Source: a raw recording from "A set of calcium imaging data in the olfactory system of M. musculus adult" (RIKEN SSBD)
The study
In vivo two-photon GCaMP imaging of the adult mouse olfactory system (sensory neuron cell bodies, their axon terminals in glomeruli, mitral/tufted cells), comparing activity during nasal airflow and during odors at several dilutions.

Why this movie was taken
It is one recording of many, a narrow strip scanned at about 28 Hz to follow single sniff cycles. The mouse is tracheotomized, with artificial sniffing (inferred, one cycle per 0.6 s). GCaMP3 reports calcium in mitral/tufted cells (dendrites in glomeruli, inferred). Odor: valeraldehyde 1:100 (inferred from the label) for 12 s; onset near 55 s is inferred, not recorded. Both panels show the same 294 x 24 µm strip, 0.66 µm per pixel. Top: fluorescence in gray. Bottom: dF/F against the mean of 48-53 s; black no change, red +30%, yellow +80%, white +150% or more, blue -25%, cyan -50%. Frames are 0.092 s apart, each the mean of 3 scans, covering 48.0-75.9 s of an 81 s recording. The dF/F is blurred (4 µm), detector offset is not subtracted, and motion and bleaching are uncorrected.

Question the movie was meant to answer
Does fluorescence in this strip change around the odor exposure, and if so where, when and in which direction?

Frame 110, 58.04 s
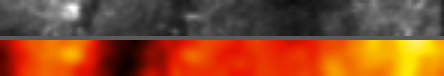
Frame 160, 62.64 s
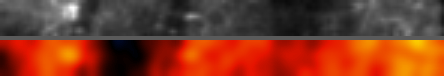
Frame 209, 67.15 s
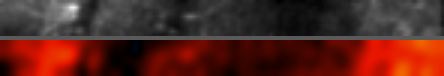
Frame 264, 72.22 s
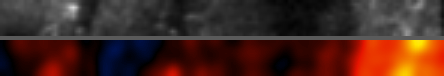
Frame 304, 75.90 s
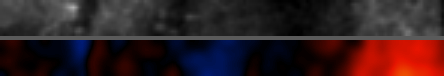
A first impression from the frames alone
Far-end dendrites brighten within one sniff of the expected odor end and stay elevated for at least 9 s. Seen: the far end had run down to about 15-30% above baseline. It steps up between 67.06 and 67.15 s, on the sniff that the middle misses, reaches about 56% by 67.89 s and still cycles between about 27% and 50% at the end. The notes find the upturn in three repeats, smaller and briefer later. Established: some mitral and tufted cells respond to falling concentration, and release from inhibition can cause rebound. Inference: the first cleaner-air sniff becomes more effective here than the last odor sniffs, so the odor may have been suppressing this territory while partly exciting it. Lingering odor fits poorly because the rise begins as the middle loses its response.

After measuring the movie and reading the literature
A fading patch brightens when the odor stops
In a mouse smell-center recording, one patch of nerve-cell branches that had faded during a 12-second odor brightened again around the odor's apparent end in all four trials of one field of view, but stayed bright to the end of the recording in only two, and the cause was not tested.

What could not be tested comes first: there is no odor trace, blank trial, dilution series or measured offset, so the cause remains inference. All evidence is one field of view, four trials, one odor.

Seen: the strip contains territories with sharp borders, probably glomeruli. All are excited near 55 s. The middle follows each sniff until about 66.8 s and stops in 4 of 4 trials. The far end, which had been fading, turns upward in 4 of 4. Steps are +0.23, +0.20, +0.10 and +0.07 dF/F against a pre-odor spread of 0.01-0.03. The rise begins on the first post-odor sniff in only two trials, exceeds the pre-odor level in three, and lasts to the end of the excerpt in two. Blur, averaging or color scaling cannot make neighboring tissue change in opposite directions. The 48-53 s reference does exaggerate the decline over trials: the pre-odor level rose about 40% while post-odor fluorescence stayed within about 10%, although the absolute step still halved.

Cause: the reader proposed that odor suppressed this territory while partly exciting it. The far end falls clearly below resting level in only one trial, the last, with reduced sniff swing there and in trial 4. In trial 1, the largest case, swing was greater in odor and fading matched the middle. Suppression is thus plausible but not shown where the effect is strongest.

The reader set residual odor aside because the middle had stopped. That does not follow, since the middle may be less sensitive. I had argued for residual odor from sniff timing. Rechecking weakened this: comparing timing across 20 seconds depends on the assumed ventilator period, and far timing relative to its neighbors changed clearly only in trial 1. What survives is local. Timing jumps earlier at odor onset and does not jump back at offset in 4 of 4. The middle also returns only partly, so an airflow or network-wide change could contribute.

The nearest opened paper, PMC6397952, reports mouse mitral/tufted cells sensitive to concentration decreases. PMC11908152 reports glomeruli responding less at high concentration, and PMC4219419 occasional mitral off-responses. The source paper was not located. What remains possibly new is staggered, trial-dependent recovery of adjacent territories: far end 4 of 4, second glomerulus 3 of 4. Dilution series, varied duration, blank-valve trials and a photoionization trace would decide between residual odor, rebound and airflow.

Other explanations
1. Release in clean air with ordinary airflow drive and intrinsic or network rebound; ~30%. For: one-sniff onset in 2 of 4; strong pre-odor sniff swing; trial 5 only returns to baseline. Against: no return jump in sniff timing at offset, 4 of 4; 9 s is long for rebound (established knowledge).
2. Cells signaling a concentration decrease as such; ~10%. For: timing. Against: published effect is per-sniff after 2-fold steps (PMC6397952). Untestable here without dilution steps.
3. Ventilator or airflow change at offset; ~10%, raised because middle and far share part of the timing shift and fitted far period is slightly longer post-odor (0.605-0.608 against 0.599-0.601 s; a phase drift would look the same). Against: opposite-sign changes in adjacent territories.
4. State drift over the session (anesthesia, sensitization) explains growing pre-odor fluorescence and swing better than carry-over might; it does not explain the upturn within a trial.
5. Peripheral adaptation or depolarization block rather than bulb inhibition: not separable; included in the best explanation.
6. Motion, focus, bleaching, display: <2%. Slow GCaMP3 decay: excluded as the signal rises.

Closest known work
Nearest: PMC6397952 (opened). Same: mouse M/T cells, 21 cell-odor pairs selective for a concentration decrease, on one-sniff scale. Differs: awake, spikes, 2-fold steps, not removal or ~9 s; most such units fire less on decreases.
PMC11908152 (preprint, opened): nearly half of M/T glomeruli respond less beyond some concentration, related to sensitivity. Supplies the rule my explanation needs; no match for 'offset' or 'rebound'.
PMC4219419 (opened): mitral cells occasionally show off-responses, citing Davison and Katz 2007 and Kato 2012. Single cells, no sniff resolution in the passage read.
PMC8059884 (opened): glutamate input to M/T dendrites includes suppressive responses and prolonged increases decaying slowly after offset.
PMC3578271 (abstract only): juxtaglomerular neurons signal offset.
PMC8474650 (opened), PMC5890244 and PMC8275716 (opened): nothing on a post-odor rise in passages searched.
LEFT AS NEW: sniff-resolved re-emergence of adjacent territories at different delays after odor, changing over repeats, in one field.

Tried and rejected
Withdrawn after a check: absolute post- versus pre-odor phase across four trials (clock-sensitive), and 'far runs down faster than the middle' (equal in trial 1, faster in 2, 4 and 5). Narrowed: below-baseline suppression to 1 of 4 clearly. Rejected: whole-field motion or focus and repeated frames; lingering odor as ruled out by the middle's loss (a less sensitive middle permits it; sensitivity untested).
RAW DATA HANDLING. The 4 um blur and 3-scan averaging cannot create a ~50 um block with opposite sign to its neighbor, but limit onset timing to about one frame (0.09 s). The 48-53 s reference contributes to the apparent shrinkage over trials. dF/F uses no offset subtraction, so amplitudes are understated. The excerpt ends at 75.9 s, so duration in trials 1 and 2 is a lower bound. A single plane cannot exclude local tissue movement under the far end alone. Region bounds in a check were mis-scaled and replaced in a check.

